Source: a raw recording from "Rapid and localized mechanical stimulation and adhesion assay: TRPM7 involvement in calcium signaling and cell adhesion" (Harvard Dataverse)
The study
The authors vibrate a soft gel beside single human umbilical vein endothelial cells (HUVECs) with a glass probe and follow intracellular calcium. One series varies the gel coating to change adhesion; another compares siRNA against the ion channel TRPM7 with non-targeting siRNA.

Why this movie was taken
It is one of many single-field recordings, here from the fully coated (control) condition: 20 kPa polyacrylamide, Sulfo-SANPAH-activated and fibronectin-coated, no siRNA, 37 C. Left: DIC. Right: same field, YPet/ECFP ratio of the Cameleon calcium sensor (higher = more calcium; blue <=1.5, cyan 2.0, green 2.7, yellow 3.7, red >=5, log scale). Brightness follows sensor fluorescence; colour in dim areas is unreliable. Widefield, 40x; pixel size not recorded (about 0.4 µm, inferred). The 21 frames are unevenly spaced: every 30 s from 0 to 150 s, then 246 and 251 s, every 10 s to 321 s, then every 30 s to 501 s. The stimulus fell in the gap between frames 6 and 7 (150-246 s): per the paper, the probe was set 6 µm from the cell edge, vibrated at about 207 Hz and lifted. The vibration is not filmed and the probe position is not logged. Fluorescence was smoothed and background-subtracted, without bleach or drift correction.

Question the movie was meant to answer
Does the calcium ratio differ before and after the stimulus and, if so, where and for how long?

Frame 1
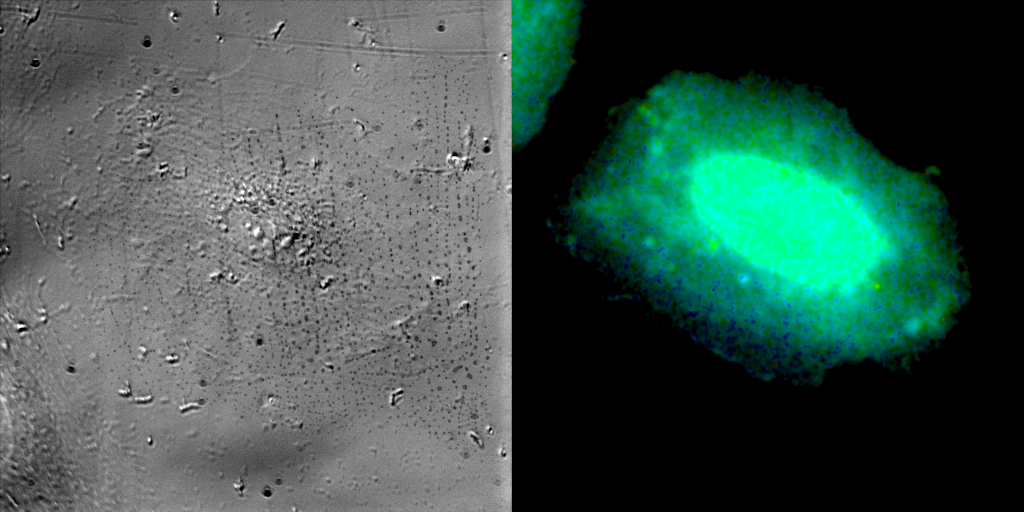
A single, well-spread HUVEC rests on soft fibronectin-coated gel, and a neighbour reaches into the field at one corner. Its integrins grip fibronectin and connect to actin, so gel movement can pull on the adhesions, cytoskeleton and membrane. Endothelial cells generally hold cytosolic calcium near 100 nM by pumping it out across the plasma membrane and into the ER. Stretch can raise it through mechanosensitive channels, with TRPM7 the study's candidate, and ER release through IP3 receptors can amplify that entry. When calcium binds Cameleon's calmodulin, the sensor folds and ECFP passes more energy to YPet, raising the ratio. The experiment asks whether vibrating the gel beside the cell does this.

For now the cell looks unstimulated: the ratio is about 2.0-2.5 across the well-lit centre, with no hot spot or wave front, though one frame cannot show that this baseline is steady. The bright oval, about 80 by 50 µm if the inferred pixel size is right, is far too large to be a nucleus alone. It is probably the thick perinuclear cell body, with the nucleus in the much smaller granule-rich centre seen in DIC; its brightness reflects more sensor or a thicker cell, not more calcium. The thin margins are too dim for their mottling to count as calcium signals. A few small puncta of slightly higher ratio, beside the oval and over granules at the corner facing the neighbour, may be sensor in vesicles, where acidity can distort the ratio.

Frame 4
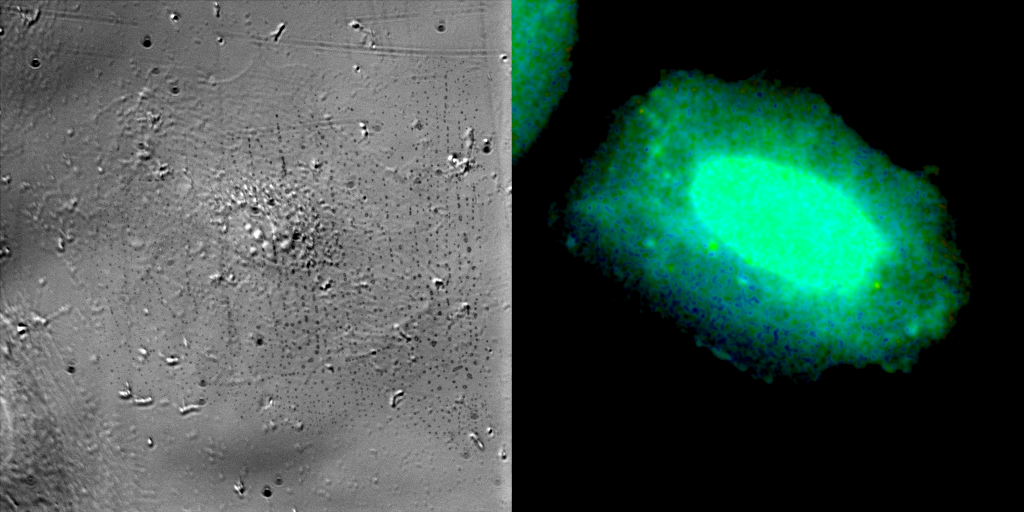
The cell is holding its resting calcium steady: across these four frames, the well-lit perinuclear cell body and surrounding cytoplasm stay near a ratio of 2.0-2.5, with no sustained rise or spreading front. Leak into the cytosol is therefore probably being balanced by plasma-membrane and ER pumps, although a brief transient could fall between samples (30 s apart on the stated schedule, which puts this frame at about 90 s rather than 75 s). The speckles in the thin margins change from frame to frame without forming a consistent pattern, as expected from noise in dim areas.

The higher-ratio puncta beside the bright oval persist in nearly the same places. That fits sensor in slow-moving vesicles better than brief calcium-release events, but does not identify the compartment. The cell also keeps its spread outline, with no sign of retraction, so its adhesions are evidently still holding. This steadiness provides the pre-vibration reference the experiment needs.

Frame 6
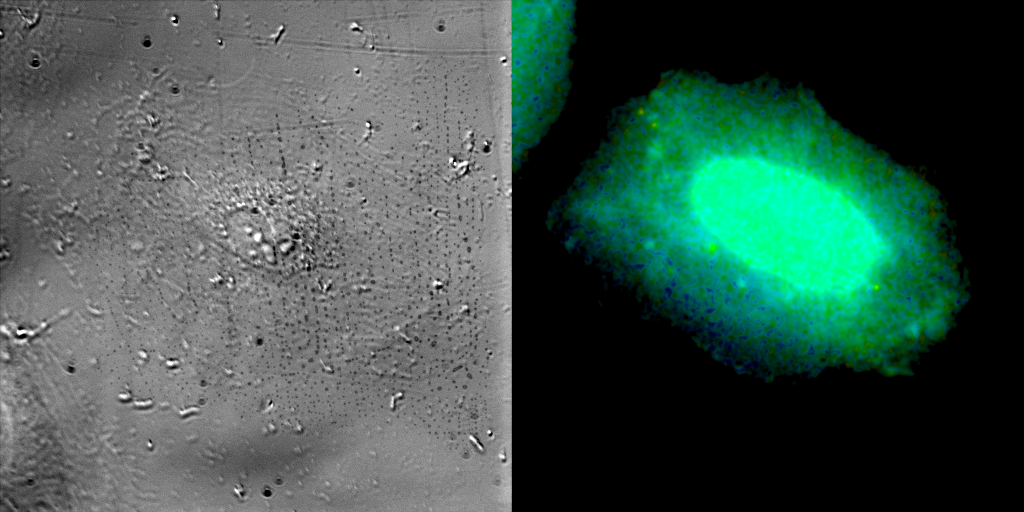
The cell still holds calcium at rest just before the stimulus. The well-lit centre stays near 2.0-2.5 with no lasting rise or front, so pumping probably still balances leak. By the stated schedule this is the sixth frame, at 150 s rather than 125 s, making it the last one before the vibration. Any later change must be judged against this baseline, with the caution that roughly 96 s go unfilmed.

One punctum beside the bright oval reads higher in a single frame and then returns, while others persist. This is probably a vesicle shifting between the two sensor exposures, if they were sequential, and it gives no good evidence of calcium release. The cell's outline shows no net retraction. DIC now outlines the compact nucleus more clearly inside the much larger bright oval.

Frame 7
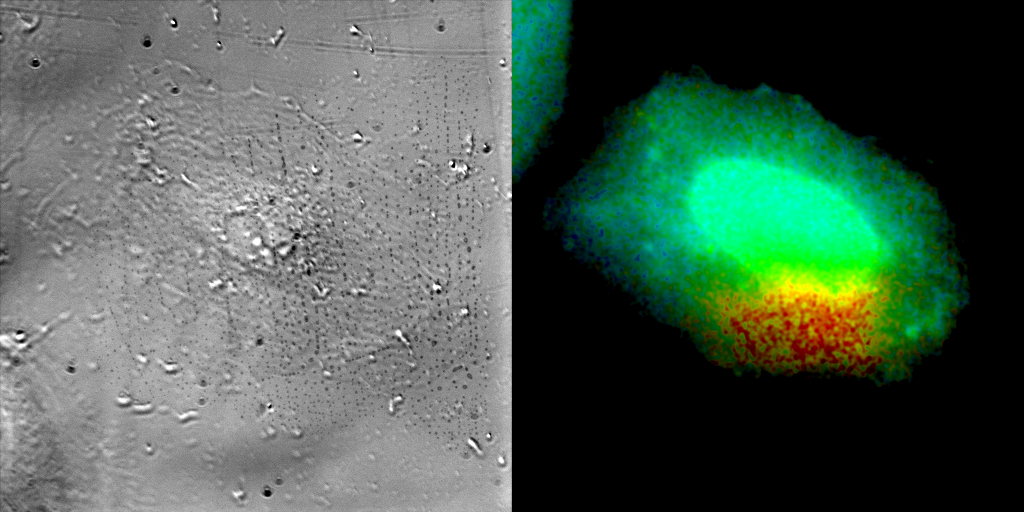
The cell now has a strong calcium rise confined to one side. By the stated schedule this is the seventh frame, at 246 s and the first after the vibration. Along one stretch of margin the ratio averages about 4.3, nearly double its baseline, with speckles at the top of the scale. It falls to about 3.2 at the near edge of the sensor-bright oval and 2.6 just inside it, while the far side and the neighbour stay near 2.2-2.3. Although that margin is dim and its fine mottling is noise, the coherent gradient far exceeds baseline flicker.

This probably marks the side nearest the probe, where gel strain would pull hardest on adhesions and open mechanosensitive channels. An earlier study with this kind of device placed the probe on this side of the imaged cell, and removing extracellular calcium abolished most responses (PMC3203865), which favours entry as the trigger. Local ER release could add to it, while buffers and pumps limit its spread. A small membrane tear could also admit calcium, though the outline shows no obvious collapse. One frame cannot identify TRPM7, or tell whether the zone is growing, holding or shrinking.

A thin ridge now runs along the opposite margin in DIC. It may be an edge starting to ruffle or retract, but focus also changed across the gap.

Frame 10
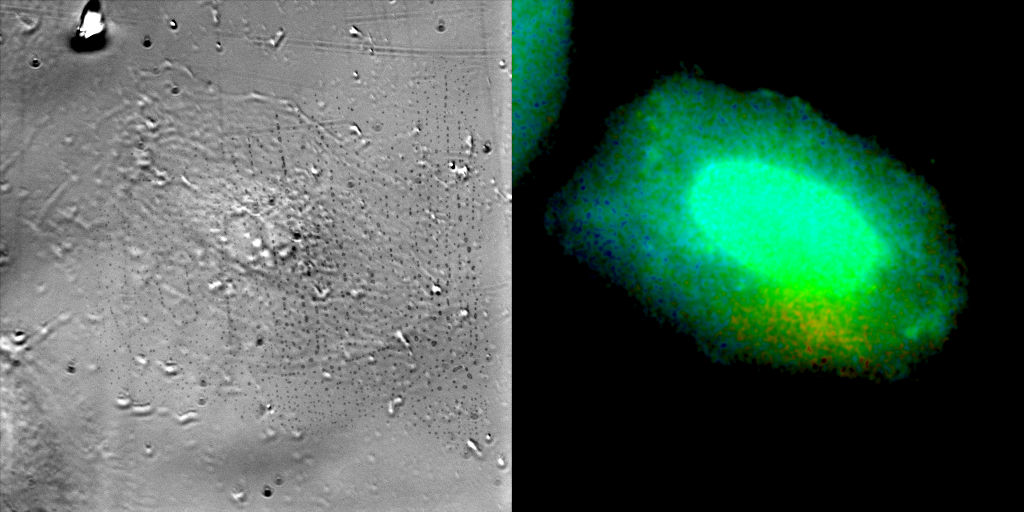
The cell first lets its calcium load spread a little along the margin, then begins clearing it. On the stated schedule these frames span 246 to 271 s. At 251 s the raised zone is wider, not narrower: the most intense part eases on one flank (about 3.75 to 3.5) but rises on the other (3.5 to 3.8), and the area above 2.7 grows by nearly a fifth. By 261 s the core has dropped from about 4.1 to 3.4, and by 271 s to about 3.15, leaving a smaller patch between the bright oval and the margin. The oval's near edge eases from about 3.2 to 2.55, and its far side and the neighbour stay at baseline.

The early widening means that diffusion, or entry that was still continuing on one flank, outran removal for the first few seconds. From 251 s the excess halves in about 20 s, so removal then exceeds entry and release. Plasma-membrane and ER pumps probably do most of the work, helped by diffusion into the rest of the cell, although no wave crosses it.

Recovery with the outline intact argues against a lasting membrane tear, but closing channels and a quickly resealed tear both remain possible. The true peak may have fallen in the unfilmed gap.

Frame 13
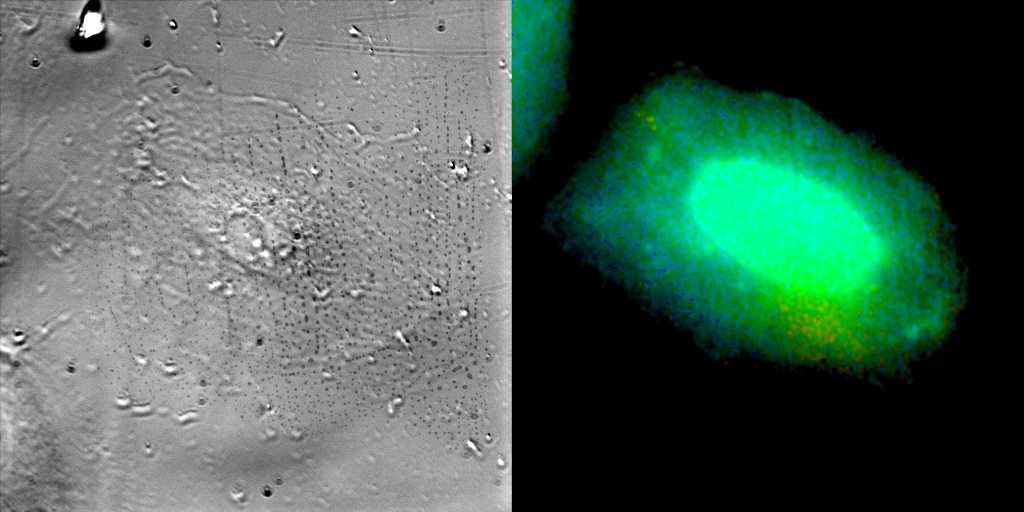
The cell is still clearing calcium, but more slowly. By the stated schedule, this interval runs from 271 to 301 s. The patch between the bright oval and the probable stimulus-side margin narrows and fades, its core easing from about 3.15 to 2.9. The oval's near edge stays a little raised, near 2.5, while its far side and the neighbour remain at baseline.

Pumps export less as calcium falls, which explains some slowing. Diffusion should also flatten a local excess, so a patch lasting at least 55 s after it was first filmed may need weak continued entry or ER release. Channels or a tear may therefore not have closed completely, although slow buffers could also prolong the tail.

Two small high-ratio puncta show near the opposite end from 281 s. Puncta of similar contrast occupied this granule-rich corner before the stimulus, and these do not spread, so vesicles are likelier than a second calcium response. The far margin's ridge grows stronger and more continuous in DIC, which fits a ruffling or retracting edge, though the focus change may contribute.

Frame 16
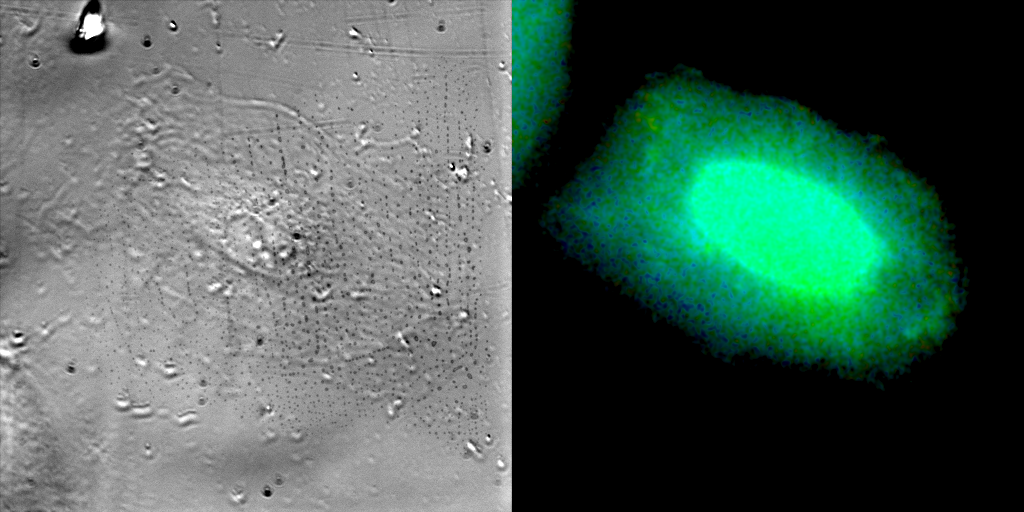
The cell has cleared most of what remained of its local calcium rise. By the stated schedule these frames fall at 301, 311, 321 and 351 s. The patch between the bright oval and the probable stimulus-side margin drops from about 2.9 to 2.65 in the first 10 s, then fades more gradually to about 2.45 at 351 s, when roughly a tenth of the excess seen at 246 s remains. The oval's near edge follows, to about 2.4. The patch fades in place and no front crosses the cell.

The drop at 311 s is confined to the patch's core; its weaker flank declines smoothly, and the step is not much larger than frame-to-frame noise. Overall the excess now halves about every 40 s, half as fast as in the first 20 s of decline. Pumping and diffusion slowing as the excess shrinks, with perhaps a little lingering entry or release, can explain this, so the movie does not mark a moment when channels closed or a tear resealed.

The rest of the cytoplasm and the neighbour stay at baseline, so there is no sign of a delayed wider response. The outline largely holds, so adhesions evidently survived the stimulus.

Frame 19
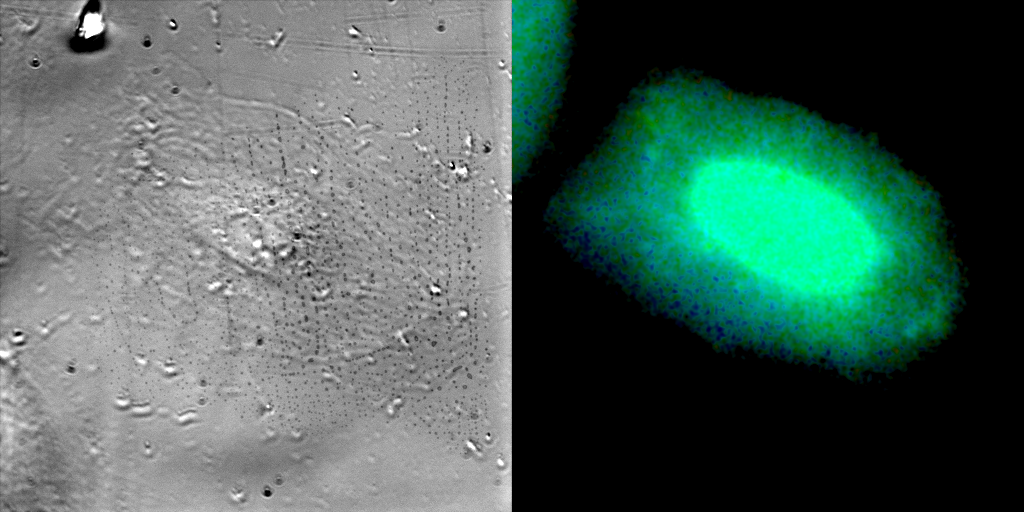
The cell produces a second local calcium rise on the side of the bright oval opposite the first, and clears it quickly. On the stated schedule it is seen only at 381 s: the ratio averages about 3.4 in the corner facing the neighbour, with spots near 4, and falls to about 2.5 at the oval's near edge. It covers roughly an eighth of the cell, against about a quarter for the first rise. By 411 s the corner is back at baseline and stays there at 441 s, so the rise lasted under 60 s. The first patch has meanwhile faded to baseline, and no front is seen linking the two.

The paper says the probe had been lifted, so direct gel strain is unlikely. Delayed ER release through IP3 receptors could produce it, as could channels opened by the cell's own pull; in other cells, myosin traction opens Piezo1 in local flickers without outside force (PMC6685976). The DIC ridge at this corner fades between 351 and 411 s while the ridge along the adjoining margin stays sharp, so the fading is probably local edge remodelling rather than focus.

A spontaneous event is also possible. The puncta seen earlier in this corner sit on granules present before the stimulus, so they still look like vesicles and do not clearly foreshadow the rise.

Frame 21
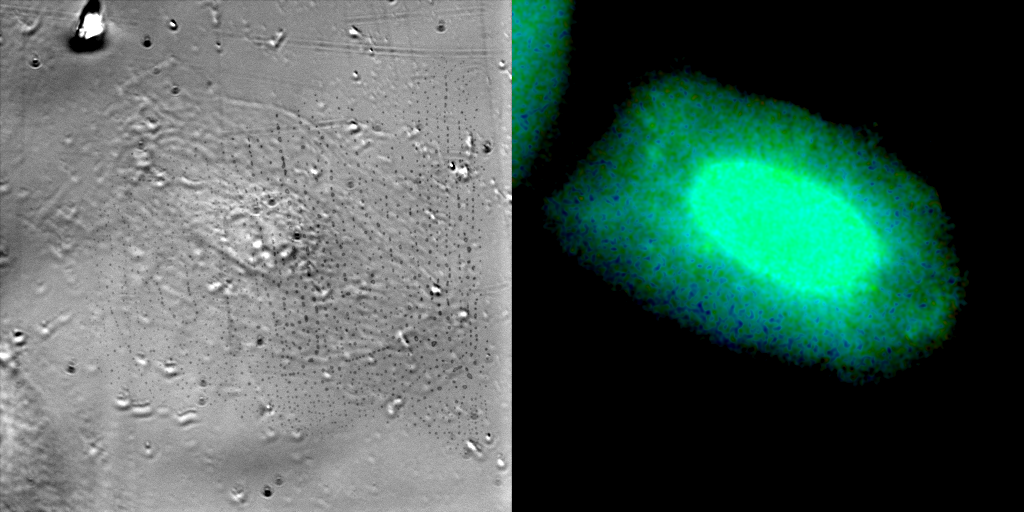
The cell is back at resting calcium and stays there through the last three samples (441, 471 and 501 s on the stated schedule). The bright oval and surrounding cytoplasm hold near 2.0-2.5, neither earlier site rises again, and no front appears. Pumping probably balances leak once more. The cell also keeps its sensor and stays spread, which argues against a lasting tear but not a quickly resealed one.

The margin is not quite still. The ridge opposite the first rise now lies roughly 3 µm further in than at 246 s, relative to debris on the gel and using the inferred pixel size. That slow creep suggests a gentle retraction on this side, perhaps actomyosin pulling in a ruffled edge.

Thin ridges at the corner nearest the neighbour sharpen again in DIC by 501 s, perhaps renewed ruffling. No clear calcium rise accompanies them, so such edge activity does not by itself require one.

For the question asked, the ratio does differ after the stimulus. A local rise at one margin largely cleared within about 105 s of first being filmed, and a briefer one followed on the opposite side. The timing suggests the vibration caused the first, but an unstimulated control of equal length is needed, and this movie cannot implicate TRPM7.

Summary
Endothelial cells keep cytosolic calcium low by pumping it out and into the ER. Gel strain can pull on adhesions and may open calcium channels. Times here follow the stated schedule. From 0 to 150 s this cell stayed at rest, with a ratio of 2.0-2.5 in the well-lit centre. At 246 s, the first sample after the vibration, one margin averaged about 4.3, grading to about 3.2 at the edge of the sensor-bright oval. The raised zone widened slightly by 251 s, then its excess halved in about 20 s and more slowly after that; about a tenth remained at 351 s, presumably as removal outpaced entry or release. A second rise, at the opposite end, appeared only at 381 s and had cleared by 411 s. The cell was at rest from 441 to 501 s, still spread and retaining sensor, though its far margin had crept in by about 3 µm.

The probe was not logged, but an earlier study with this kind of device placed it on the side of the image where the first rise began (PMC3203865). The first rise also began on this side in the four other vibrated cells compared that responded. A high-contrast object beyond the opposite corner first appears at 261 s and is absent at 246 and 251 s, so it is probably drifting debris rather than a mark left by the probe.

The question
Partly answered. The ratio does differ: the frames at 0-150 s show a steady baseline, and those at 246-271 s show a strong rise at one margin, while the oval's far side and the neighbour stay near 2.2-2.3. It largely cleared by 351 s, about 105 s after first being filmed; onset and true peak fall in the 96 s gap. The 381 s frame adds a brief rise at the opposite end, and 441-501 s show recovery. Timing suggests vibration caused the first rise, and none of six cells compared, this one included, showed any such rise in the 120-150 s before stimulation. Three other coated cells also responded, while of two on uncoated gel one rose weakly and one hardly at all. A sham control is still missing, and TRPM7 is not tested here.

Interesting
1. The first rise stayed local, without a visible wave. In the earlier study 80% of control cells responded globally, and mostly local responses appeared when phospholipase C or ER stores were blocked (PMC3203865). So entry here may have failed to trigger regenerative ER release, or buffers and pumps confined it. Confinement in the filmed frames is fairly certain; the cause is not. Faster imaging with an IP3-receptor blocker or calcium-free medium could separate entry from release.

2. The second rise was first seen 135 s after filming resumed, with no visible link to the first. Another coated cell of the dataset also rose at its far pole, about 20 s after its first rise was filmed, and there the signal spread through the cell. This hints that a delayed far-side event can follow stimulation. It could be delayed ER release, traction-driven entry or spontaneous activity. The event is real but was sampled once; its cause is a guess. Long sham recordings and traction-force imaging would test this.

3. A DIC ridge along the margin opposite the first rise appeared across the gap, strengthened until about 321 s and crept slowly inward, still visible at 501 s. Its portion at the second rise's corner faded by 411 s and returned by 501 s. These may be ruffling and mild retraction from mechanically triggered actin remodelling. Confidence is moderate for the movement but low for its cause, because focus also changed across the gap. Labelled actin imaged alongside calcium, with focus locked and probe position logged, would test this.

